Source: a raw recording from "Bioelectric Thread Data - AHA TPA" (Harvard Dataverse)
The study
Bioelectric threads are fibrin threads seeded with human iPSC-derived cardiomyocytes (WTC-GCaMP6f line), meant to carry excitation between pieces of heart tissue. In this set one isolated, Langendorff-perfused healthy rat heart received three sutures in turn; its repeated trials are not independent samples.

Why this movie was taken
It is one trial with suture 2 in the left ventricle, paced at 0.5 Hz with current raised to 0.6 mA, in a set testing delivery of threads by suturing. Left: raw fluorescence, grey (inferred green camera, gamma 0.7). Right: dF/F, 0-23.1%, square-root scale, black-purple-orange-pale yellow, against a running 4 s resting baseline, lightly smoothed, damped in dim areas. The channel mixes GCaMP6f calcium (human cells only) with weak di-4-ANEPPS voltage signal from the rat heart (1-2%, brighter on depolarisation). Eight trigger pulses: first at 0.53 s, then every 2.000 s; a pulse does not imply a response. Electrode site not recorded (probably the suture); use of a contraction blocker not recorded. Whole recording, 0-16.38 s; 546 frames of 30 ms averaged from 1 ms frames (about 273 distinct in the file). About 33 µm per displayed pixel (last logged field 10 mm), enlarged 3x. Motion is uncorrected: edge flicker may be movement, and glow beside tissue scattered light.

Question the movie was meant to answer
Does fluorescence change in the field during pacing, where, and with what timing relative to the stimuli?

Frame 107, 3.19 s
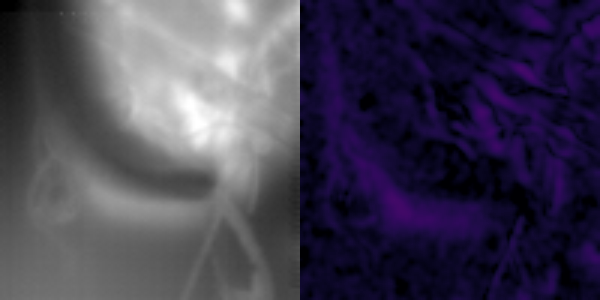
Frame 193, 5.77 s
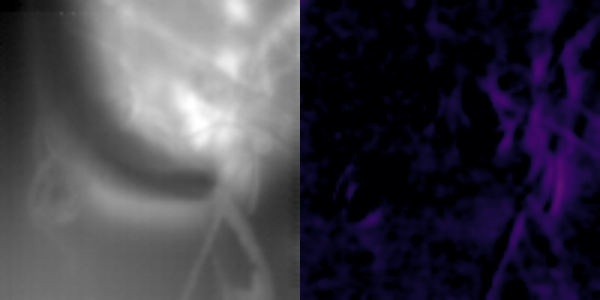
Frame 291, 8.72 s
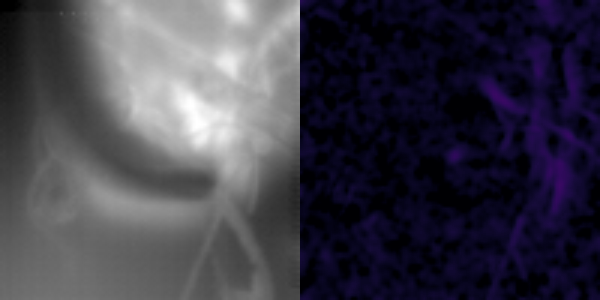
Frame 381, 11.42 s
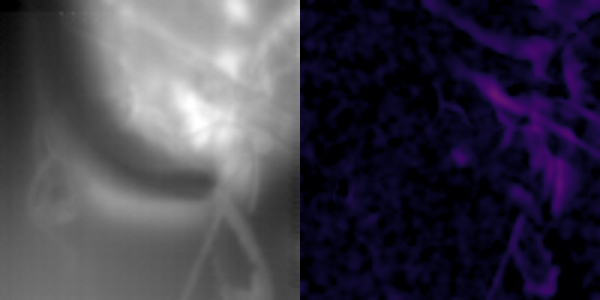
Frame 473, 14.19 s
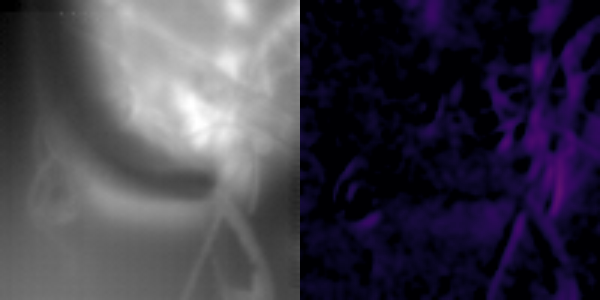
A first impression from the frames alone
Weak ventricular focus fires about every 4 s; the thread may follow every second discharge. Seen: the small focus lights at 3.73-4.18 s, 7.93-8.72 s and 11.42-11.66 s (noted peaks near 3.8, 8.0 and 11.6 s). The thread transient accompanies the first and third but not the second. At 11.42 s the focus is already lit while the thread shows only a faint patch at its junction end, so the focus leads. Inference: a small group of human cells in or on the wall may be a slow pacemaker at the buried end of the same thread, with exit block or 2:1 conduction into the free limb. This would explain the direction away from the heart and the ~7.9 s thread interval without pacing or stretch. Weaknesses: there are only three discharges, their intervals differ (about 4.2 and 3.6 s), and no clear fourth discharge appears in the 15.39 or 15.87 s frames.

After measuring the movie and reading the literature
Buried thread tip and free limb usually co-fire
In 6 of 8 firing events a small spot thought to be the buried tip of the human-cell thread and the thread's free limb lit about 0.1 s apart, in either order, and each once fired without the other, so the spot is not a fixed pacemaker skipping every second beat.

Human heart cells on a fibrin thread can beat by themselves. The first reader proposed that a dim spot on the ventricle is a pacemaker at the thread's buried end and that the free limb follows every second discharge.

No test of physical continuity was possible: the link is hidden, and the 1 ms and voltage data were not available. Everything here comes from one heart and one suture.

The observation holds. In 016 the spot (A) discharges at 3.38, 7.67 and 11.27 s, 15-24 times baseline noise, from the raw panel. The limb follows 2 of 3, by 0.13-0.15 s, and is silent at 7.67 s (0.4% or less). It is not a steady 4 s rhythm: nothing appears after about 13 s, and the 15.87 s spot is a separate focus, B.

The other trials narrow the interpretation. Of eight event groups in four trials, six involve A and limb: A first four times, limb first twice, lags 0.10-0.14 s, with no sign flips on noise resampling. One is A alone and one limb alone. Thus 3 of 7 limb events start before or without A, which the first reader listed as refuting a focus-driven limb. Six of 7 limb events lie within 0.2 s of A against 0.34 expected by circular shift (window chosen afterwards). In 013 and 014 A is the end of an elongated segment in the heart outline. My reading is that A is the tip of a buried thread piece, joined to the limb by a weak link able to carry activity either way.

Against this: limb-first is confined to 013/014 and A-first to 016/017, so direction changed between trials, not beats, and the electrode was moved between them. The segment is barely visible in 016. Each failure was seen once. A's identity across trials, its automaticity and the cause of failure are untested.

Two timers are not excluded. The glow below the heart steps about every 8.05 s with or without pacing, and 3 of 8 groups, including both joint events in 016, begin near a step; 5 of 8 do not, and many steps evoke nothing. Six of 7 initiations in paced trials fall 0.75-1.14 s after a pulse (p = 0.054).

The record mentions cell shearing only; no source paper was found. PMC7523067 already shows graft regions uncoupled from each other and activation changing from beat to beat. What is left is the setting, a freshly sutured thread, and the counts: a new case of a known kind.

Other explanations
1. A as sole pacemaker, 2:1 exit block, about 5%. For: 016 (A first 2 of 2, one missed). Against: 3 of 7 limb events precede or lack A; two limb events cannot fix a ratio.

2. Common bath or mechanical trigger firing both parts without coupling, about 15%. For: glow below the heart steps down about every 8.05 s with or without pacing. In 016 the steps (mid 3.12, 11.19 s) precede both joint events by about 0.1-0.2 s; in 017 one joint event (11.39 s) coincides, though that step's midpoint (11.46 s) is slightly later. So 3 of 8 groups lie close to a step, and the 7.9 s limb interval has a candidate timer. Against: 5 of 8 are away from steps; both steps in 015 and in 013 evoke nothing; first steps of 014 and 017 evoke nothing; Rayleigh p = 0.59. The surge may trigger A while coupling explains the limb.

3. Pacing, about 5%. 6 of 7 initiations in paced trials fall 0.75-1.14 s after a pulse (Rayleigh p = 0.054), unresolved. The remaining limb-only event, 0.11 s after 017's first pulse, could be capture; most pulses evoke nothing.

4. Scattered limb light or motion, about 3%. A fires with the limb silent once, and is silent during a full limb transient once.

5. Rat myocardium, about 2%. It beats every ~0.32 s.

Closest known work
Nearest: PMC7523067 (opened, passages). GCaMP3 hESC-cardiomyocyte grafts in guinea pig hearts ex vivo. Fig 2 legend: two graft regions uncoupled from host and from each other, ignoring the stimuli; text and Movie 1 legend: activation patterns that vary from beat to beat. Same: separate human graft regions, variable direction, stimulus-independent. Left as new: a freshly sutured thread, with a counted buried-part/free-limb relation (6 of 8 joint, 4 out and 2 in, 1 failure on each side).

PMC4498815 (opened, passages): epicardial patches on rat hearts, slow and uncoupled; one patch had sub-regions attributed to likely fragmentation. Differs: week 4, no timing between fragments in the passages read.

PMC5003011 (opened, passages): fibrin sutures with mesenchymal cells in rat heart; no suture electrical activity in the passages read.

PMC6004416 (not opened, abstract): contractile fibrin microthread with human cardiomyocytes; heart delivery and conduction block not in the abstract.

PMC517946 (not opened, abstract): two separately beating myocytes joined by a channel synchronise; cell pair in culture.

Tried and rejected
Fourth A discharge after 11.6 s: absent. B as the same focus: about 1.1 mm away, other times; onsets 4.26, 9.30, 15.54 s in 016. B as driver of A: B precedes A by 0.45 s once (017) but fires without A in 015 three times. In 017 a 20% onset for B at 0.66 s, near the limb-only event, is a slow baseline rise; its 50% onset is 1.41 s. Annulus scan as null: contaminated by displacement, not usable as a false-positive rate. Rayleigh test against the surge p = 0.59; against stimulus phase p = 0.054. Slow 1-2% bumps at A in 013, 014, 015 and 017 follow bath steps and were not counted. First registration script failed, rerun in a check. Conduction speed not given: too few frames along the limb.

